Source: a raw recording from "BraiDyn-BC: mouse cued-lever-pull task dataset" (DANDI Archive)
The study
25 mice learned over 15 sessions to pull a lever with the right forelimb after a tone for water, while calcium activity was imaged across the dorsal cortex. The same mice were also imaged at rest and, later, anaesthetised during sensory stimulation.

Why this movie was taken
It is one of many recordings, a resting session after training day 7; nobody chose it for its content. The mouse (VG1-GC#109, female, VGluT1-Cre::Ai162, 125 days) is awake, head-fixed and satiated, with no tones or rewards and the lever free. GCaMP6s in excitatory neurons reports population activity, not single cells, through intact skull. Olfactory bulbs top, visual cortex bottom, left hemisphere left. Left panel: blue-excited fluorescence. Right panel: blue minus violet dF/F against each pixel's 25th percentile in the clip, -9.6% (black) to +38.2% (white); some blood-flow signal remains on vessels. 199 frames, 0-59.4 s, 0.3 s apart, each averaging 9 raw frames, so faster changes are blurred. No scale. Lever pulls: scattered 0-26.2 s and 48.0-59.3 s. Licks: briefly near 9.8, 17.4 and 22.3 s, then often 41.2-58.2 s. Body movement (session average 1): highest 2 s means at 10-12 s (4.0), 26-28 s (6.2) and 44-46 s (3.8); low (0.2-0.3) at 28-40 s.

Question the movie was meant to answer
How does activity across the dorsal cortex vary over time at rest, and does it relate to spontaneous movement, lever pulls or licking?

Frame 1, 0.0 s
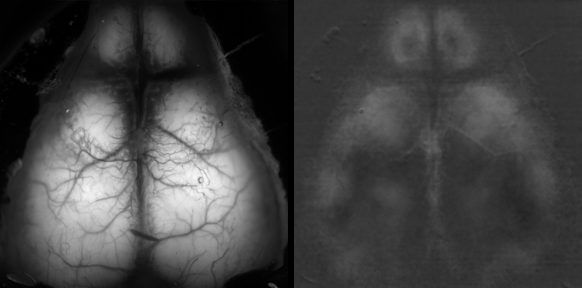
The mouse's dorsal cortex works as linked sheets of excitatory neurons: frontal motor areas at the front, somatosensory areas behind and to the sides, retrosplenial cortex along the midline, visual cortex at the back, with the olfactory bulbs ahead. Calcium enters these neurons when they fire and GCaMP6s brightens, so each pixel sums many cell bodies, dendrites and axons, with a decay that outlasts the spikes. In the fluorescence panel, the indicator is spread through both hemispheres and bulbs, while haemoglobin in surface vessels and the sagittal sinus absorbs light. With no tone or reward, the recording asks whether activity follows self-generated movement, lever pulls and licking, or varies on its own; in other mice, spontaneous movement and arousal drive much of it.

At the start, the cortex is in a moderately active, regionally uneven state. Frontal motor cortex on both sides and a band down the lateral margins sit several percent above their low baseline, and the bulbs form raised rings, while central somatosensory and parietal cortex stays near baseline. The two sides match closely, as expected from callosal links and shared inputs. The pulls scattered through this period could contribute, but one frame cannot show that. The bright midline and vessel lines are probably residual blood signal.

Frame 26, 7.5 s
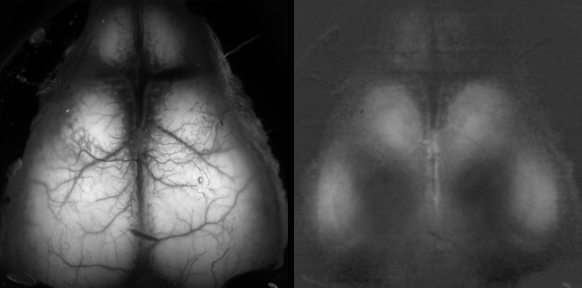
The cortex is switching between opposed bilateral network states within a second or so. At 1.2 s central parietal and visual cortex are active while frontal motor and lateral cortex drop below baseline, and by 2.1 s all these areas have sunk below it together. Frontal and lateral patches return at 2.4 s, just as a pull begins; parietal cortex leads again at 3.3–3.6 s, and by 5.1 s the balance has reversed. A diffuse rise follows at 6.3 s, beside a brief pull. At 7.2 s central, retrosplenial and visual cortex sink, and 0.3 s later the frontal motor areas and a lateral patch, perhaps whisker, face or secondary somatosensory cortex, fire strongly while posterior cortex climbs back to baseline. So the quiet centre noted at the start was only one moment of this exchange.

Distant areas rising together, mirrored across the midline, suggest shared corticocortical, callosal and thalamic drive, with competition or arousal perhaps setting which group dominates. The bulbs are slightly raised during the posterior phases and dim in the shared low at 2.1 s, so they go with posterior rather than frontal cortex. Pulls at 2.3–3.0, 6.2 and 7.4 s could contribute to the frontal rises, but licking is unlikely because none is recorded until 9.7 s.

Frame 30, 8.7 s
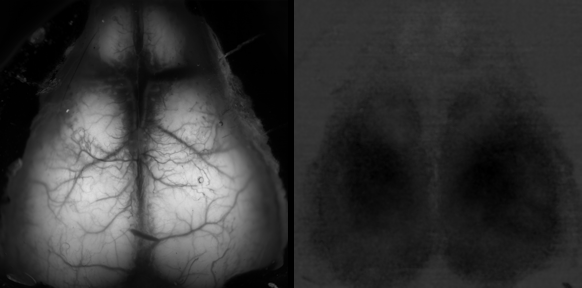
Excitatory activity now collapses across almost the whole dorsal cortex instead of passing from one network to the other. The frontal motor and lateral fields weaken from 7.8 s, when central cortex rises only slightly, then all sink together. A lateral part of frontal cortex holds out on both sides until 8.4 s, after its medial part has faded. By 8.7 s both hemispheres are below baseline, deepest in central somatosensory and parietal cortex. The parietal group therefore need not take over when the frontal group falls, which weakens strict competition as the explanation.

A bilateral loss this broad suggests withdrawal of shared thalamic or neuromodulatory drive, or a brief synchronised pause in firing. Spiking probably dropped earlier than the signal, because GCaMP6s decays slowly. Imperfectly corrected blood-volume change could deepen the dip.

The olfactory bulbs brighten at 7.8–8.1 s while cortex is fading, then return to baseline, supporting a partly separate drive, perhaps sniffing. This lull precedes the first recorded licks.

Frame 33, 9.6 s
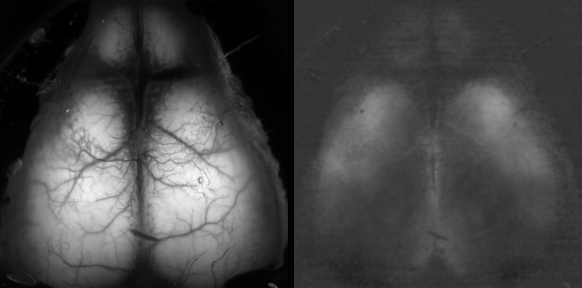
Excitatory neurons in frontal motor cortex fire again on both sides, ending the lull within about 0.3 s, and activity then extends into lateral cortex. At 9.0 s the frontal fields are already about 8% above baseline, equally on the two sides, while central parietal cortex remains suppressed. By 9.3 s the active zone runs back along both lateral margins, probably through the face and forelimb sensorimotor areas. By 9.6 s the frontal fields strengthen further and the parietal centre has climbed back to about baseline. Retrosplenial cortex also seems to rise, though midline vessels contribute.

This front-first order fits motor preparation: a lever pull is recorded from 9.5 s and licks from 9.7 s, so frontal cortex leads the pull by about 0.5 s. In other mice, pyramidal neurons of anterolateral motor cortex change with both spontaneous licking and pulling, but carry licking information only from about 0.2–0.3 s before contact [PMC10255067], so preparation may not explain the whole lead. From 9.0 s faint outlines of tissue edges and a hair suggest that the mouse may already have begun to move. The bulbs barely change, so this drive is mainly cortical.

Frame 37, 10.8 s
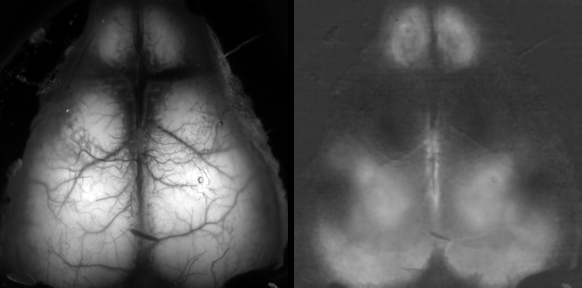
Excitatory activity passes from frontal and lateral cortex to posterior cortex in both hemispheres during a sustained lever pull, as the strong body movement begins. The frontal fields weaken at 9.9 s, medial part first, while central and visual cortex climb. At 10.2 s the two groups overlap, and by 10.5 s frontal motor cortex is near baseline while the central patches, probably limb and trunk somatosensory with adjoining parietal cortex, and a broad visual territory are clearly active, about 17% above baseline; both strengthen by 10.8 s.

Motor drive around the pull (9.5–10.9 s) and licks (9.7–9.9 s), then somatosensory feedback from the moving limb and body, could explain this order, with arousal probably recruiting visual cortex. Because both hemispheres rise alike, feedback from the right forelimb alone is not enough. A lateral somatosensory patch, the one that fired with frontal cortex at 7.5 s, stays dim between the two posterior fields, so the recruitment is selective. Yet the same alternation occurred earlier, so an internal network switch remains possible.

The bulbs brighten sharply from 10.5 s, probably with sniffing or arousal, so they join about 1.5 s after frontal onset. Sharp midline and vessel lines suggest blood-flow or motion residue.

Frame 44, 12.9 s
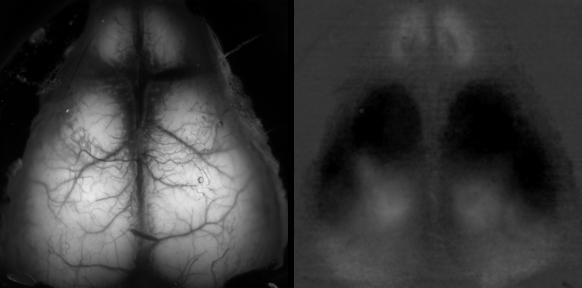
Posterior cortex stays active through the strong body movement and subsides as it ends, while frontal motor and lateral cortex fall far below baseline. The central somatosensory and parietal patches hold until 12.3 s, well after the pull ended at 10.9 s, with the left becoming the stronger, and visual cortex stays raised; all fade by 12.9 s. This sustained activity fits limb and trunk feedback plus arousal, with the fall partly slowed by GCaMP6s decay.

Frontal motor cortex darkens from about 11.1 s, so vigorous movement does not simply raise its activity. By 12.9 s the low zone joins the lateral somatosensory fields in a band on both sides. It keeps deepening while posterior cortex fades, so posterior activity alone probably does not hold it down. Reduced thalamic drive or local inhibition is plausible, but a delayed blood-volume rise after the 9.0–9.6 s frontal activation, imperfectly corrected, could exaggerate the depth.

The bulbs peak near 12.0 s, then drop quickly, roughly with the movement, consistent with sniffing or arousal.

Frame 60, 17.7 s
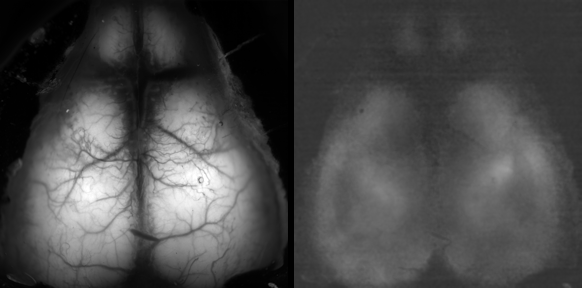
Excitatory activity recovers from the deep frontal-lateral low in two steps, returns to the frontal motor areas, then spreads into a broad bilateral state. After its deepest point at 13.2–13.5 s the low still fills lateral cortex at 13.8 s; by 14.1 s every area is briefly above baseline, but lateral sensorimotor cortex sinks again by 14.7 s. Frontal motor cortex is active on both sides from 15.0 s and stays so through 17.1 s. Medial frontal fields and lateral somatosensory patches fire together at 15.6 s, and at 16.2 s the right patch is the stronger, while central parietal and visual cortex are slightly low. By 17.7 s the lateral margins, somatosensory and visual cortex are active, and frontal activity has weakened medially.

The spread coincides with a pull at 17.3 s and licks at 17.3–17.5 s, so orofacial and limb feedback or arousal could contribute. But the frontal activity precedes them by over 2 s, too long to be obviously preparation, and no pull is recorded from 10.9 to 17.3 s, so an internal state or an unmeasured movement is likelier. The brightest somatosensory focus, in the right hemisphere, does not fit simple feedback from the right forelimb. The bulbs dip during the frontal phase and recover slightly with the spread, again suggesting separate drive.

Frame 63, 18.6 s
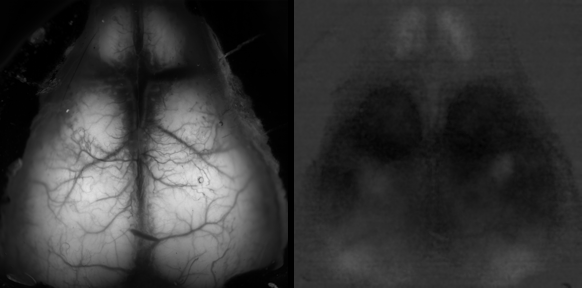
The cortex shuts down again from front to back, in under a second, ending the broad active state. Medial frontal motor cortex goes first: by 18.0 s it is near baseline while lateral, somatosensory and visual cortex stay active. By 18.3 s these fade too, visual cortex falling about 0.4 s after frontal cortex, and by 18.6 s the frontal fields and the lateral somatosensory patches are well below baseline on both sides. Only small somatosensory foci, clearest on the right, and patches of posterior visual cortex remain.

Such a fast, bilateral loss probably reflects an abrupt withdrawal of drive or active inhibition, and the short front-to-back delay suggests that it is passed between areas rather than imposed on all at once. A similar frontal-lateral low followed frontal activation at 9.0–9.6 s. Its return while body movement is at or below average suggests that vigorous movement is not required. A delayed, imperfectly corrected blood-volume rise could deepen it, especially along the sharp rear frontal border near large vessels.

The bulbs brighten at 18.0–18.3 s as cortex falls, as at 7.8–8.1 s, hinting at a recurring sequence, perhaps linked to sniffing.

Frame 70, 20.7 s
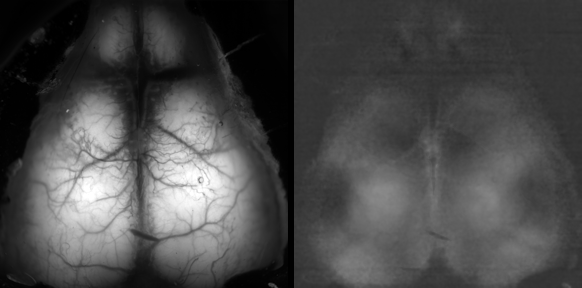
The cortex leaves its shutdown in two attempts, the second producing a strong, posterior-led active state. Activity bottoms out across both hemispheres at 18.9 s, and posterior cortex and small anterolateral frontal patches partly recover by 19.2 s. By 19.8 s frontal, lateral and central cortex is silenced again, while posterior visual cortex stays at or slightly above baseline. Central somatosensory-parietal and visual cortex then lead the recovery at 20.4 s. By 20.7 s they are strongly active and lateral frontal cortex has joined, but the lateral somatosensory patches and medial frontal cortex lag.

Such repeated bilateral collapse and rebound suggests shared thalamocortical drive waxing and waning, perhaps with arousal. Recovery within 0.3–0.6 s is fast for blood volume, making neuronal change the likelier main cause of the dips. No licks or pulls are recorded during these swings; body movement is low until 20 s and moderate after it, so it may help the second recovery but not explain the first. Sharp midline lines at 20.7 s are probably blood-flow or motion residue.

The bulbs fade by 18.9 s and stay low at 19.8–20.1 s, weakening the suggested link between cortical lulls and bulb activation.

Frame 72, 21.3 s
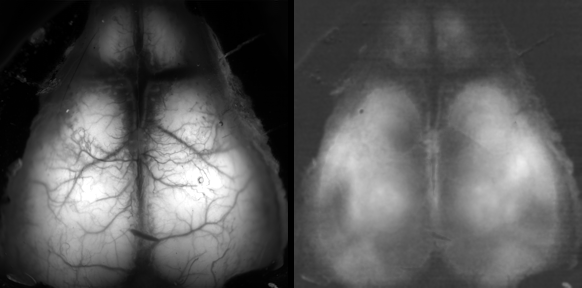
The posterior-led recovery becomes a near-global burst as excitatory neurons in frontal motor and lateral sensorimotor cortex fire strongly on both sides. At 21.0 s the change is modest: the central somatosensory-parietal patches strengthen and lateral frontal cortex creeps up. Within the next 0.3 s the frontal fields rise from about 7 to 19% and the lateral margins surge from about 13 to 30%, strongest in a right lateral focus, probably face or forelimb somatosensory cortex. Visual cortex changes little, and a medial strip behind the frontal fields stays comparatively low. The lateral somatosensory patch behind these foci jumps too, from about 4 to 19%, though it stays weaker than its neighbours.

The posterior group stays active through this surge, so the two networks can add together as well as alternate. Such a jump is too fast for blood flow alone and suggests shared thalamocortical or arousal drive, with orofacial or forelimb preparation possible: a lick follows at 22.3 s and a pull at 22.4 s, about 1 s later, a longer lead than at 9.0 s. Faint tissue and hair outlines at 21.3 s suggest a slight shift, so movement may already have begun.

The bulbs brighten at 21.0 s, before the frontal surge, perhaps with sniffing, and do not surge with it.

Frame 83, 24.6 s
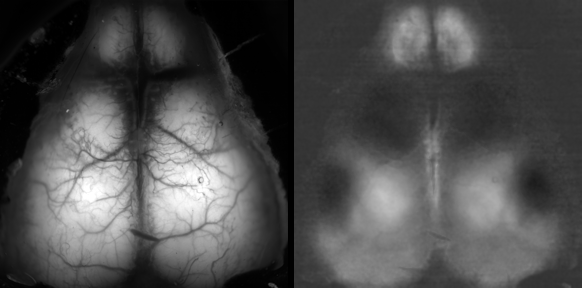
The burst peaks in the lateral sensorimotor fields, then excitatory activity drains from front to back and leaves a posterior-and-bulb state. At 21.6–21.9 s both lateral foci, probably face or forelimb cortex, fire most strongly, at least 38% above baseline, and the lateral somatosensory patch behind them is also well raised, while visual cortex fades. This just precedes the lick at 22.3 s and pull at 22.4 s, consistent with orofacial and forelimb motor drive. Medial frontal cortex weakens by 22.5 s and the lateral foci by 22.8 s. By 24.0 s frontal motor cortex and the lateral patch have returned to baseline or slightly below it, while central somatosensory-parietal and visual cortex remain active through 24.6 s.

This repeats the order of 9.0–12.9 s, again beside a lick, pulls (22.4, 23.2–23.5 and 24.0 s) and raised body movement, two to three times average. Limb and trunk feedback could therefore sustain the posterior activity, although a recurring internal sequence is not excluded. The lateral patch loses nearly all its burst activity while its neighbours stay active, so its drive ends separately, through lost thalamic input or local inhibition.

The bulbs rise steadily from 21.0 s and stay high, perhaps with sniffing.

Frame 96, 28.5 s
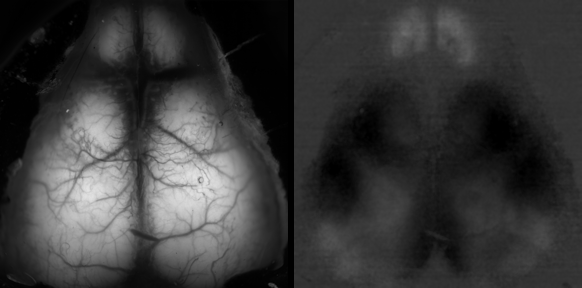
The strongest body movement of the recording (26–28 s) intensifies posterior and bulb activity already under way, and excitatory activity collapses as it ends. Posterior cortex first sags at 24.9–25.5 s while frontal motor cortex and the lateral somatosensory patches sink to about 8% below baseline, although movement is already high and a pull begins at 25.5 s. The central somatosensory-parietal patches strengthen again by 26.4 s and are brighter at 27.3 s, joined by posterolateral foci, probably lateral visual or auditory cortex, and by the bulbs. Limb and trunk feedback, arousal and sniffing could drive this. Most frontal cortex remains near baseline, although a small medial motor zone rises on both sides.

Between 27.9 and 28.5 s posterior activity falls sharply and almost synchronously across areas; lateral frontal and lateral somatosensory cortex drop deepest, while retrosplenial cortex falls below baseline. This simultaneity suggests withdrawal of a shared drive, such as arousal and sensory feedback, with imperfectly corrected blood volume perhaps deepening the low. The bulbs dim but stay above baseline.

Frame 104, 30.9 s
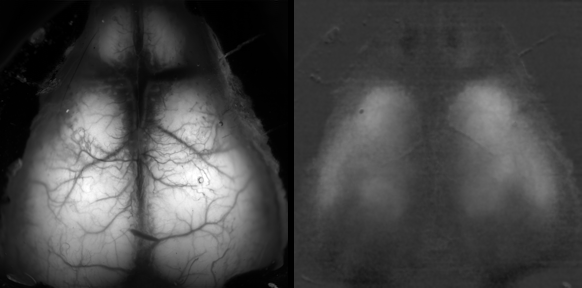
Excitatory neurons in frontal motor cortex now fire again while the mouse is almost still, with no pulls or licks recorded. The low deepens to 28.8 s across frontal and lateral cortex. By 29.4 s both frontal fields are about 7% above baseline, while central cortex remains suppressed and retrosplenial and visual cortex sink by a similar amount below it, so front and back again move in opposite directions. Activity reaches back along the medial motor strip by 29.7 s and dips slightly at 30.0 s, with an oblique low band, probably limb somatosensory cortex, behind it. By 30.6 s a stronger second wave fills frontal and central cortex, then runs back along both lateral margins by 30.9 s, while visual cortex stays near baseline.

This repeats the front-first order of 9.0–9.6 s, so that sequence needs neither licking nor vigorous movement, which weakens my motor-preparation reading. Internally generated drive is likelier: in other mice, anterolateral frontal cortex fluctuates most strongly, and bilaterally, during quiet rest [PMC10592480]. Small whisker or facial movements remain possible.

The bulbs fall to baseline by 28.8 s, then below it, consistent with less sniffing or arousal.

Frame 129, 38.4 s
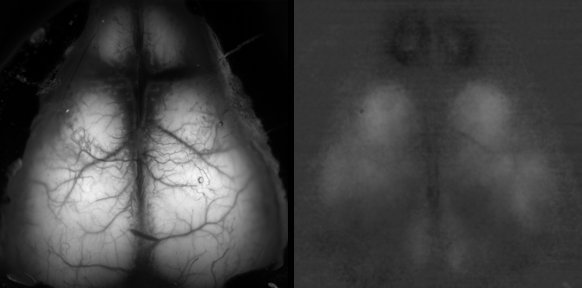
With the mouse almost still and no pulls or licks recorded, the cortex passes from its frontal-lateral state into a midline-centred state and back. At 32.1 s frontal motor cortex and the lateral sensorimotor fields are active while the central patches have faded. By 33.3 s the frontal fields weaken, central somatosensory-parietal cortex falls slightly below baseline, and retrosplenial and medial visual cortex rise slightly; a weak diffuse rise follows at 33.6 s. At 34.8–36.0 s activity, though modest, is concentrated in medial motor cortex, continuing along the midline toward retrosplenial cortex, with separate lateral foci, perhaps whisker or secondary somatosensory cortex. The frontal-lateral pattern returns by 37.2 s with posterior cortex several percent low, which then recovers by 38.4 s.

My two-group alternation was therefore too simple: medial and lateral frontal areas can separate. Cingulate and retrosplenial cortex are coupled in a default-mode-like network in awake rats [PMC3220684], which could explain the midline strip. The medial motor and lateral foci could equally be a whisker sensorimotor circuit, active without any recorded body movement. Internal dynamics remain likely, but whisking is unmeasured.

The bulbs stay below baseline throughout, lowest near 32 s, consistent with reduced sniffing or arousal.

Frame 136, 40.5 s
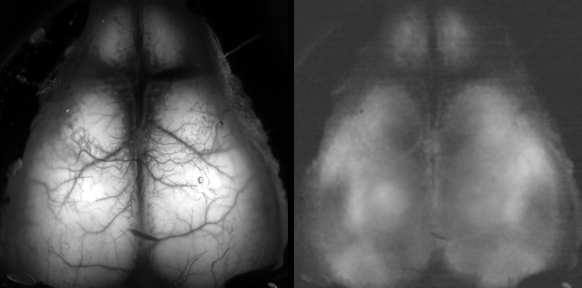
The quiet state ends with a brief widespread pause, after which the cortex and olfactory bulbs rise together into a broad active state. Frontal and lateral activity fades from 38.7 s, and by 39.6 s central and lateral cortex is about 4% below baseline, shallower than the earlier shutdowns, with frontal cortex close to baseline. Parietal and visual cortex recover first, at 39.9 s. By 40.2 s the rise is widespread, and by 40.5 s the lateral sensorimotor fields fire most strongly, about 23% above baseline, with a distinct left central focus, probably limb or trunk somatosensory cortex. Medial frontal cortex and the lateral somatosensory patches lag on both sides.

This repeats the posterior-then-lateral order of 20.4–21.3 s, again about a second before licking (from 41.2 s), but here no pull follows, so preparation to pull is not needed to produce it. The bulbs, below baseline since about 29 s, begin rising at 39.9 s, the right more clearly, so returning arousal and sniffing are a likely shared cause. Body movement is about twice average from 40 s, so early movement could contribute; sharp midline vessels suggest motion or blood-flow residue.

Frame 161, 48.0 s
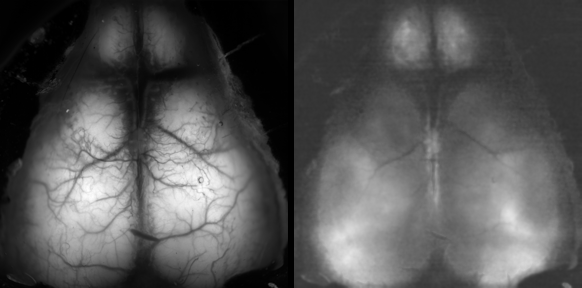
Excitatory activity stays high through licking and body movement, but its centre moves backward through the cortex over several seconds. Lateral sensorimotor cortex peaks at 40.8 s, before the first lick contact (41.2 s). At 42.0–42.3 s the right posterior somatosensory and posterolateral cortex then fires at least 38% above baseline, far more than the matching left area, while the left central and visual foci also brighten. No pulls are recorded, so this right-sided burst reflects licking, another movement such as whisking, or internal drive.

Frontal motor cortex at first follows the lick bouts: it weakens at 42.9 s as the first bout stops and rises again at 43.5 s as the second starts. It falls to near baseline during the 44–46 s movement, while parietal cortex and the bulbs stay active, and the long bout from 46.7 s lifts it only slightly, so licking does not keep it raised. Oblique posterolateral bands, perhaps higher visual, posterior parietal or whisker cortex, peak on both sides near 47 s and only partly fade by 48.0 s, while movement remains above average. The bulbs peak near 45.0 s, then dim, consistent with sniffing. The midline changes from dark to bright, probably blood-flow or motion residue, so retrosplenial activity is uncertain.

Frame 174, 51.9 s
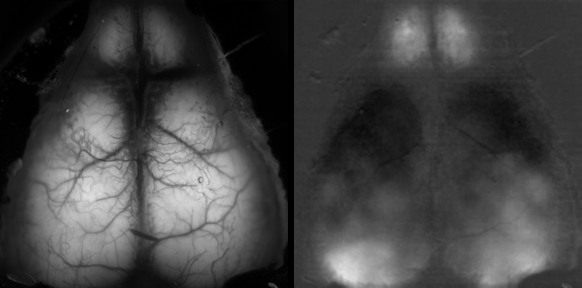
Posterior and lateral cortex sag and fire in a new burst during licking and lever pulls, then frontal cortex shuts down as the licking stops. The posterolateral bands weaken to about 17% by 48.9–49.2 s, when frontal and medial cortex are near baseline. Lateral somatosensory and visual cortex rise diffusely at 49.8 s and peak around 50.7 s, with lateral foci on both sides, probably whisker or secondary somatosensory cortex, and a left central focus. Frontal motor cortex joins only weakly.

The right lateral focus is strongest, at least 38% above baseline, so right-forelimb feedback from the pulls at 49.6–49.8 and 50.3–50.5 s alone is a poor explanation; whisking, licking or arousal could contribute. Between 51.3 s, when the lick bout ends, and 51.9 s frontal and anterolateral cortex drops from above baseline to well below it on both sides, while visual cortex stays active, most strongly on the left. Loss of orofacial drive could therefore contribute, and the speed again favours lost thalamic drive or inhibition over blood volume alone, though faint tissue and hair outlines suggest slight movement.

The bulbs hold up during the sag, dim as cortex rises, then brighten by 51.3 s. Unlike at 40.5 s, they oppose cortex, so their coupling probably varies with state or sniffing.

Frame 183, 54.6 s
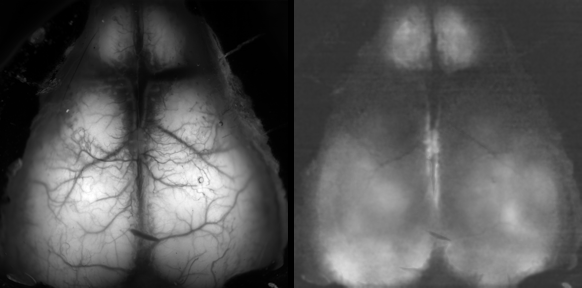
The shutdown spreads to lateral and central cortex before excitatory neurons recover into a broad posterior state. The low deepens in frontal and anterolateral cortex to 52.5 s. By 52.8 s frontal cortex has partly recovered and the deepest low lies in lateral somatosensory cortex, on both sides. Visual cortex weakens but stays above baseline. This shift of the low suggests inhibition or lost excitation passing through corticocortical or thalamocortical links, but the areas' lowest points differ by only about 0.3 s, so a shared loss of drive remains possible.

By 53.4 s nearly all cortex is back above baseline, too fast for blood volume alone. Central and lateral somatosensory cortex then strengthens, and visual cortex, briefly fading on both sides near 54.0 s, rises again by 54.6 s; frontal cortex lags. The low fills the pause between two lick bouts (51.3–53.1 s), with no pulls recorded and body movement about average, and recovery starts as licking resumes at 53.1 s. Licking, or the arousal and orofacial drive that goes with it, could therefore help set this state.

The bulbs dim until about 53.1 s and brighten as cortex rebounds, perhaps with sniffing. The sudden midline streaks are probably blood-flow or motion residue, not retrosplenial firing.

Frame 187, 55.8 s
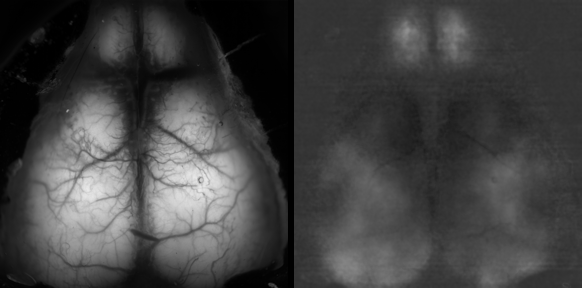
The posterior burst peaks and then drains away across most of the cortex at once. At 54.9 s excitatory neurons in central and lateral somatosensory cortex are at their strongest on both sides, and frontal cortex rises only slightly. All areas then lose activity between about 55.0 and 55.5 s. Medial frontal cortex, which started lowest, ends about 3% below baseline at 55.5 s, with retrosplenial cortex near baseline, and the lateral margins sink to a few percent above it by 55.8 s. An oblique band, probably limb and adjoining parietal cortex, and visual cortex, stronger on the left, stay weakly active.

This pause differs from the one at 51.9–52.8 s: it is shallow, it centres on medial rather than anterolateral frontal cortex, and it comes while licking continues and no pull is recorded, so it needs no break in licking. The near-simultaneous loss fits withdrawal of a shared thalamic or arousal drive better than a spreading wave. The slower posterior fade may partly be GCaMP6s decay.

The bulbs dim sharply as cortex peaks, then hold well above baseline as it sinks, so their drive remains separate, perhaps sniffing. The midline streaks fade sharply within 0.3 s, too fast for indicator decay, supporting a motion or blood-flow origin.

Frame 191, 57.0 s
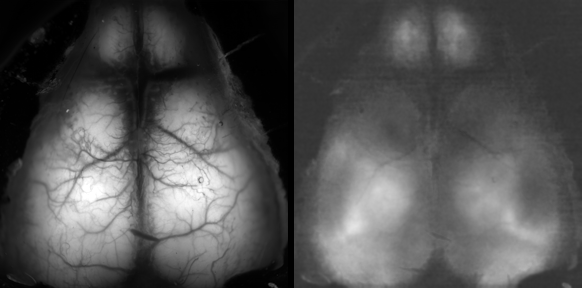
Posterior cortex reignites within about a second, first diffusely and then in focused fields, so the shutdown at 55.8 s was only a brief pause. By 56.1 s both hemispheres rise, and frontal cortex recovers only to slightly above baseline. Excitatory neurons in the posterolateral fields, perhaps higher visual, posterior parietal or whisker cortex as at 46.8 s, then sharpen into a left focus and a right oblique band by 56.7 s. The central patches, probably limb or trunk somatosensory cortex, peak later, from 57.0 s, more strongly on the left.

The left bias fits right-forelimb feedback around the single pull at 56.6 s better than earlier right-led bursts did, but the left posterolateral lead is already present at 56.4 s, just before the recorded pull, which argues against feedback alone; motor drive, arousal or an internal sequence could start it. The lateral somatosensory patch dims while its neighbours brighten, clearest on the right, so recruitment is selective, perhaps through local inhibition or weak sensory input.

The bulbs dim as cortex rises, then partly recover by 57.0 s, again opposing it.

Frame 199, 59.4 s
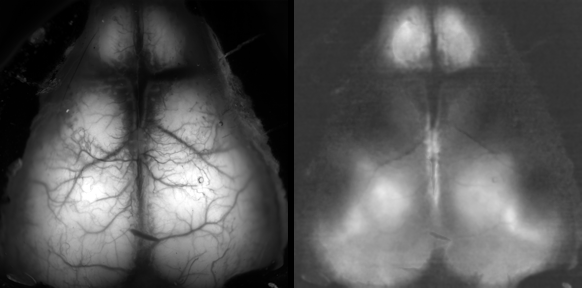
Excitatory activity spreads sideways, then contracts into the posterior-and-bulb state seen at 24 s. By 57.9 s the lateral margins have filled in on both sides, including the lateral somatosensory patch, so its exclusion at 57.0 s was only a delay. Frontal motor cortex rises modestly on both sides. Between 58.5 and 59.4 s frontal and lateral sensorimotor cortex then sinks back toward baseline, without falling below it, while the central patches, probably limb or trunk somatosensory cortex, strengthen to about 29%, the posterolateral bands persist and visual cortex recovers.

Opposite changes in neighbouring areas fit local inhibition or redirected thalamic drive better than loss of one shared drive. Licking ends at 58.2 s, just before the switch, while pulls (58.4–58.9 and 59.3 s) and raised body movement accompany it, so lost orofacial drive and added limb feedback could together produce this pattern. Similar states occurred without pulls, so behaviour probably biases a recurring sequence rather than dictating it.

The bulbs dim until 58.2 s, then brighten strongly as lateral activity declines, perhaps with sniffing. The midline streaks return, probably blood-flow or motion residue.

